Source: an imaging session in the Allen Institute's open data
# Running and rest put different cells to work in deep visual cortex

For an hour, a mouse watched eight pictures it knew well, with nothing to do and nothing to earn. It ran for 48% of that hour and sat still for 50%, in five alternating spells of each. Deep in its primary visual cortex, total activity was only about 1.4 times higher during running. That modest figure hides a large change in which cells were active. During running, some sixty neurons supplied four fifths of the activity, and the population reported nearly every picture correctly. At rest those neurons faded, and a different, smaller set took over, with just four cells supplying almost half of the total.

The running cells did not need the mouse to run. When the pupil of the resting mouse widened abruptly, they usually came back for about one second, and the picture became easier to read from the cortex.

## The circuit and the experiment

The recording follows 132 excitatory cells in one plane, 375 micrometres below the cortical surface, in a female mouse 165 days old. That depth corresponds roughly to upper layer 5. Pyramidal cells in this layer combine local visual input with feedback from other areas, and send the result to the rest of the cortex and to targets below it. The layer is inferred from depth, and the targets of these particular cells are unknown.

The cells made the calcium indicator GCaMP6f, which brightens when a neuron fires, and were imaged 31 times a second. "Activity" here means the summed size of a cell's calcium transients. It favours bursts and misses many single spikes. The glow of the surrounding axons and dendrites, called neuropil, has been subtracted from each cell.

The mouse had been trained to lick for water when a repeating picture changed, and had seen these pictures in 47 earlier sessions. On this day the spout was withdrawn. Each picture appeared for a quarter of a second, followed by half a second of grey. The picture changed 353 times, and 190 flashes were left out. Grey screen came before and after the hour, and a short film was shown ten times near the end. Running averaged 13 cm/s, with the pupil 1.7 times as wide as at rest.

All measurements below come from this one session. Findings from other work are named as such.

## 1. Two groups of cells take turns

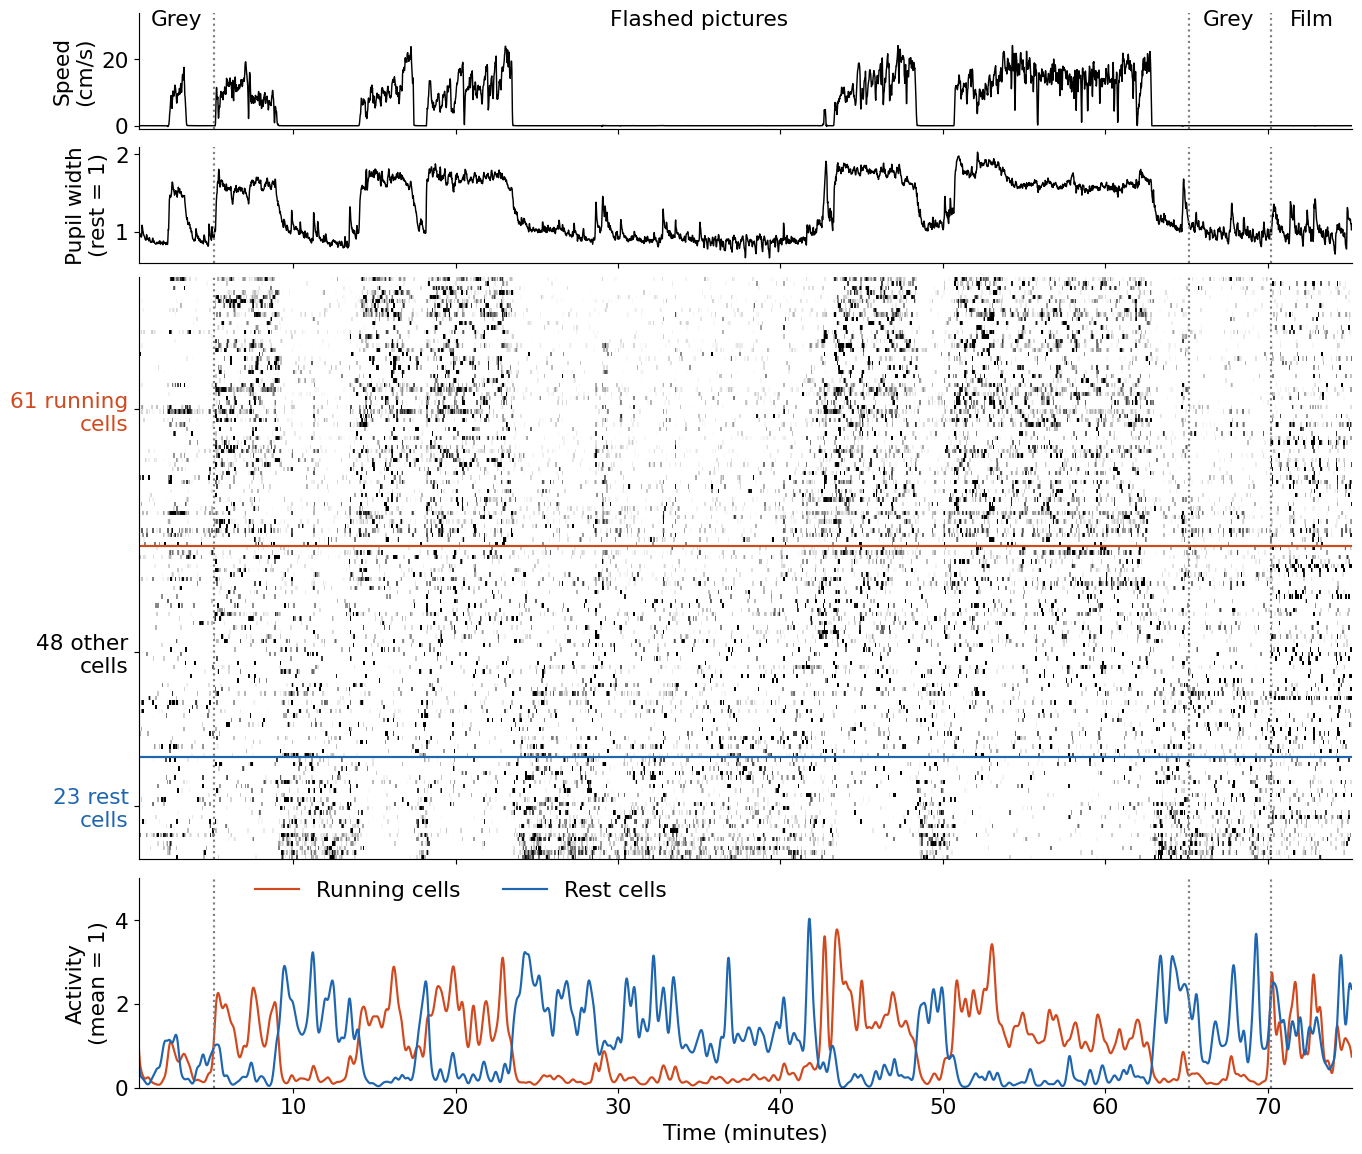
Each row of the central panel is one cell, with darker marks for more activity relative to that cell's own range. Sixty-one cells (46%) were at least twice as active during running as at rest, in both the first and the second half hour. Call these running cells. Twenty-three (17%) met the opposite condition and can be called rest cells. With behaviour shifted in time against the activity, only about three and five cells qualified. The groups are the two ends of a graded spread. They were also unevenly placed, with 20 of the 23 rest cells in one half of the imaged field.

The preferences were strong and stable. Cells that favoured running in the first half hour were typically 4.9 times more active during running in the second. For cells that favoured rest, the corresponding factor was 3.6. Running cells supplied 82% of the plane's activity during running and 19% at rest. Rest cells supplied 4% and 68%.

Four rest cells stood out. Each produced six to ten large transients a minute at rest and fewer than one a minute during running. Together they accounted for 47% of resting activity and 2% of running activity. They largely fired at different moments from one another, and somewhat more between pictures than during them. Rest cells were not blind, since the activity of 20 of the 23 varied with the picture being repeated. But only six gave a clear flash-by-flash response at rest, and none did during running.

The brain shifts slightly when a mouse runs, which could carry cells out of focus. That does not fit here. Baseline brightness barely changed between states, and the rare transients that those four cells made during running were about as large as their resting ones. Slow drift cannot explain an exchange that reversed with every spell.

One observation limits the interpretation. During the only minute of running in front of a grey screen, rest cells as a group were not suppressed, although they were already quiet on that opening screen, at under a third of their later resting level. Most running cells also needed pictures: leaving aside the gap cells described below, they reached only 30% of their usual running activity on grey. The exchange may therefore depend on state and visual input together. A plausible mechanism is that running strengthens both the visual drive to one group and the inhibition that this drive recruits onto the other. In other work, on more superficial layers, running increased the activity of all three major classes of inhibitory cell during visual stimulation (Pakan and colleagues, 2016).

## 2. Running triples the response to a picture and keeps the tuning

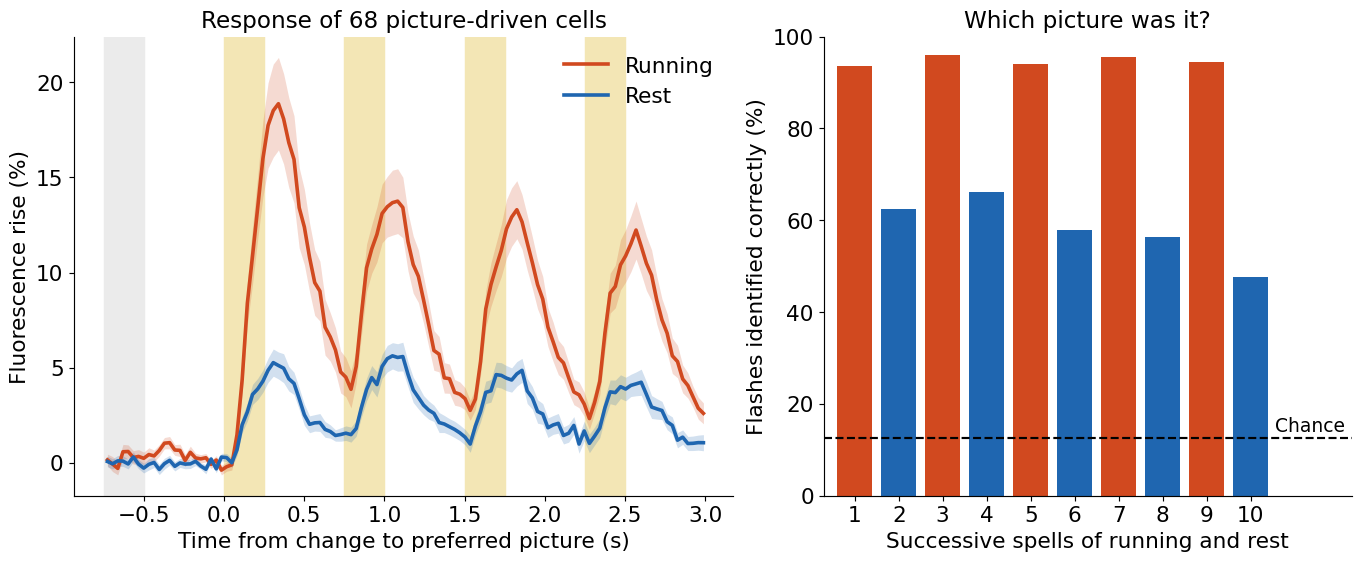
Sixty-two cells responded clearly to at least one picture during running, against 34 at rest, and 68 did so in one state or the other. The left panel shows their response when the preferred picture arrives and then repeats, with its flashes marked in yellow. Averaged over all its flashes, that picture raised fluorescence by 6.9% during running and 2.4% at rest. The 28 cells that responded in both states ranked the pictures much the same way in each, with a median correlation of 0.93.

The population's report of the picture changed accordingly. From the rise in brightness at a single flash, a simple readout tested on new trials named the correct picture 95% of the time during running and 58% at rest (right panel). Chance is 12.5%. Every running spell scored 94–96%, and every rest spell 48–66%.

These scores, like those quoted below, are a floor. A better readout, which allows for the fading of earlier calcium, reached 99% during running and 80% at rest, and did as well on the very first flash of a new picture. The resting cells thus still identified most flashes, and running removed nearly all the remaining errors.

The improvement behaved like a switch. Accuracy was 93% at a slow walk of 3–8 cm/s and 95% at all higher speeds, and the responses themselves grew no larger with speed. The eye sat in a different position during running, but flashes seen with roughly matching gaze still gave 91% against 55%.

Acetylcholine is a good candidate for the switch. Yogesh and Keller (2024) found that cholinergic axons in mouse visual cortex signal whether the animal is moving more than how fast. Stimulating those axons enlarged the responses of layer 5 cells without driving the cells by itself. The pattern here fits, although no transmitter was measured.

## 3. At rest the picture still reaches the tissue

The resting cortex was not cut off from the eye. The neuropil began to brighten within about 80 milliseconds of each flash in both states. Its response to a repeated picture at rest was 78% of the running value. Cell bodies kept about 60% when averaged over all cells and pictures, while the picture-driven cells kept only 35% of their response to a preferred picture. Rest thus cut the strong, selective responses more than the diffuse one. Because the neuropil includes the cortex's own axons and dendrites, it cannot show whether the loss begins here or earlier in the visual pathway.

Nor had the quiet cells lost the ability to respond. The mouse sat still throughout the film, yet 106 cells followed it more consistently than chance, most of them weakly. These included 28 of the 34 cells that had responded clearly to the flashed pictures only during running. A minority of running cells responded strongly enough to bring their group near its running level, while the rest cells stayed active (far right of the first figure). With a moving scene, the two groups could work at once.

The resting response also had a different shape. During running, the neuropil rose to one broad crest. At rest it peaked twice, at about 0.15 and 0.34 seconds. Its irregular fluctuations also had about three times more power, spread across 1–5 cycles per second with no distinct rhythm. In other work, familiar stimuli evoke oscillations near five cycles per second in mouse visual cortex, which would fit the spacing of the two peaks. The second peak could also simply be a response to the picture's disappearance.

## 4. A widening pupil marks one second of stronger responses

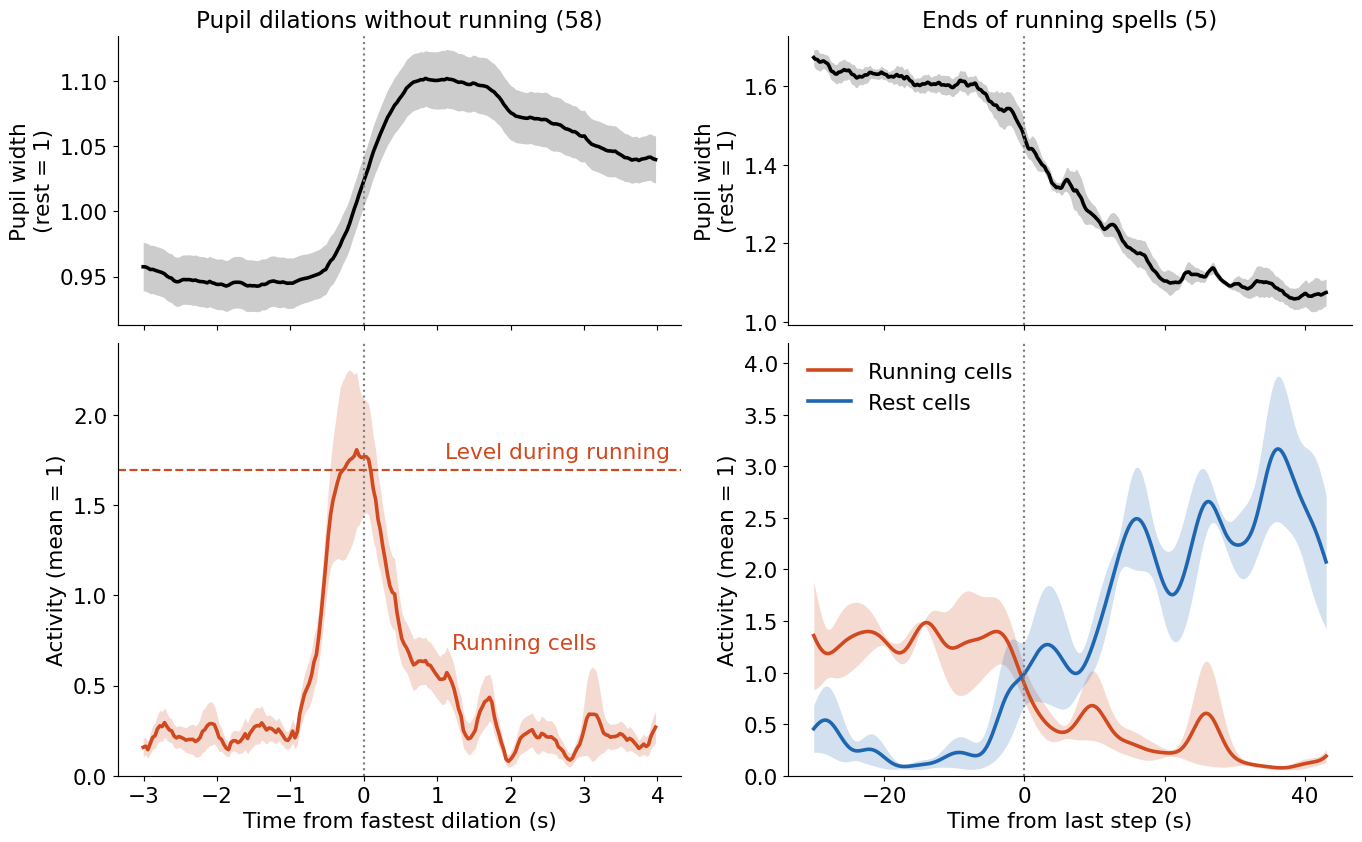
While the mouse sat still during the pictures, its pupil widened abruptly 58 times, about twice a minute, by 17% on average. Around the moment of fastest widening, running cells raised their activity sixfold, averaging 90% of their level during real running (left panels). The increase appeared in 48 of the 58 events. A few large events lift the average, and the median event reached about half that level.

The burst lasted about 0.9 seconds and peaked 0.8 seconds before the pupil did. It carried visual information. Responses to preferred pictures roughly doubled, and the 77 flashes that fell within a burst were identified correctly 78% of the time, against 57% for other resting flashes. One to three seconds later the pupil was wider than it had been during the burst, yet activity was back near baseline and accuracy was 48%. Extra light entering the eye therefore cannot explain this benefit.

Picture changes did not set off these events more often than chance, and a smaller burst accompanied 18 dilations in front of the grey screen. The burst persisted, at reduced size, in the events with the least eye movement and in those with the least brain movement. On average the brain jiggled slightly more at these moments, so whisking or small shifts of posture probably accompanied many of them.

Rest cells were not suppressed during these moments. The two groups thus do not form a simple seesaw, in which a rise in one immediately forces down the other.

Reimer and colleagues (2016) showed that rapid dilations follow brief activity in noradrenaline axons, while the sustained dilation of running goes with sustained cholinergic activity. A reasonable guess is that a brief pulse of such modulators is enough to open the visual cells, while silencing the rest cells takes a longer exposure.

## 5. Running cells lead the first step, and rest cells trail the last

The mouse set off six times during the pictures, including one brief false start. Each time, running cells were already more active in the last second before the wheel moved, on average seven times their earlier resting level. The pupil had also begun to widen, and the brain's jiggling had doubled, so the mouse was probably already stirring. Since similar bursts occurred dozens of times with no running afterwards, they probably reflect the arousal that precedes a start and not a command to move.

At the five stops (right panels above), most of the visual advantage went quickly. Accuracy, judged on only about 30 flashes each side, fell from roughly 90% near the end of running to 58% in the first five seconds of rest, although the pupil was still 1.4 times its resting width. What remained of the running cells' activity faded over about half a minute.

Rest cells took longer. They reached about half their eventual level in the first ten seconds and approached the full level after 10–20 seconds, as the pupil narrowed. They were most active around half a minute to a minute after the stop. By then the brain had long since settled back into position. In the one rest that lasted more than ten minutes, their activity eventually sank to about half of that peak.

The change of state therefore seems to have a fast part, which sets most of the visual gain within seconds, and a slow part, which releases the rest cells over ten seconds or more. Slow clearance of a modulator, or rebound from minutes of inhibition, could produce the second. With so few transitions, these timings are approximate.

## 6. State matters at least as much as the recent history of pictures

As is usual in visual cortex, a changed picture drew a larger response than a repeated one. Allowing for calcium left over from earlier flashes, the first flash of a preferred picture evoked 1.9 times the response of late repeats during running, and 1.5 times at rest.

The decline ran differently in the two states. During running, the second flash had already fallen to 70% of the first. At rest the second flash was nearly as effective as the first, and the response sank to about 60% by the sixth. This is what one would expect if adaptation depends on use, so that a strong first response leaves more depressed synapses or more inhibition behind it.

State could cancel the advantage of a change. A newly changed picture at rest evoked only half the response of a well-worn repeat during running, although the two were about equal when only the sharp onsets of transients were counted. An area downstream that judged changes by the size of these cells' responses would also need to know the animal's state.

The length of the preceding series made no detectable difference to the change response. A single omitted flash gave no clear recovery during running, and about 30% at rest. There was only a hint of longer memory: in both states, pictures that returned within 20 seconds drew roughly 20–30% less response than those absent for longer. This rests on 23 quick returns during running and 36 at rest, and could be chance.

The mouse itself still reacted to changes, despite the missing reward. Its speed dipped briefly by 0.7 cm/s with each repeated flash and by 2.0 cm/s with a change.

## 7. A few cells fill the gaps between pictures

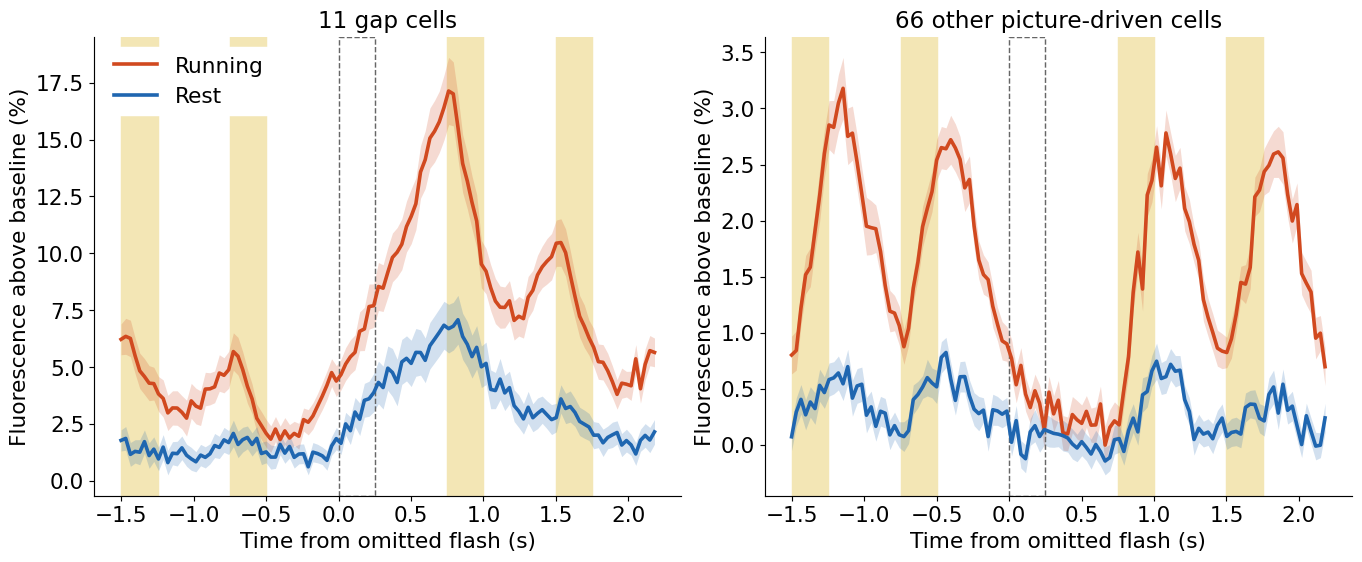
Eleven cells (8%) ran opposite to the flashes. During running their activity began to climb about 0.3 seconds after a picture disappeared, and was cut off within roughly a tenth of a second of the next one. When a flash was omitted (dashed outline), they kept climbing. Their fluorescence stood 2% above baseline just after a picture, 5% at the end of an ordinary gap and 17% at the end of an omission. By then these few cells supplied 70% of the plane's activity, with about a third of their share coming from one cell. Ordinary picture-driven cells showed no response to the missing flash.

At rest the same ramp reached only 7%. Membership of this group cut across the first division: seven were running cells and three were rest cells. Two of those rest cells ramped strongly only when the mouse was still.

Such a ramp could be taken for a signal that an expected picture has failed to appear, but two observations favour a simpler account. The climb began before the picture was due and continued smoothly through that moment. And during the minute of running on plain grey, before any picture had been shown that day, the group was about as active as at the end of an omission, though one cell contributed most of that. On grey at rest it stood only 3% above baseline. Most of these cells are probably driven by running or arousal and inhibited by each picture, recovering over a second or more.

Garrett and colleagues (2020) described similar ramps with familiar pictures in VIP inhibitory cells of the upper layers, and found them rare among excitatory cells there. A 2025 electrode study of the same task likewise found uninterrupted ramps in visual cortex, with no response timed to the omission. This plane shows that a small set of deep excitatory cells can carry a large ramp with no task to perform, and that it is larger during running in most of them.

## What this suggests about the circuit

In this mouse, deep visual cortex was busy in both states. During running, many tuned cells gave an almost error-free account of the screen, and a few others marked the blank intervals. At rest, a handful of cells dominated with large, loosely timed transients. The account of the screen was weaker but still readable, and it sharpened in one-second episodes of arousal.

If running cells and rest cells project to different targets, a change of state would alter which parts of the brain hear most from visual cortex. That is a guess which one plane in one animal cannot test. It would take recordings from layer 5 cells labelled by their destination, made while a mouse alternates between running and rest as this one did.

Sources: Pakan and colleagues, eLife 2016 (PMC5030095); Yogesh and Keller, eLife 2024 (PMC11281783); Reimer and colleagues, Nature Communications 2016 (PMC5105162); Garrett and colleagues, eLife 2020 (PMC7043888); omission study, Science Advances 2025 (PMC12094227); familiarity rhythms, Journal of Neuroscience 2021 (PMC8018737).

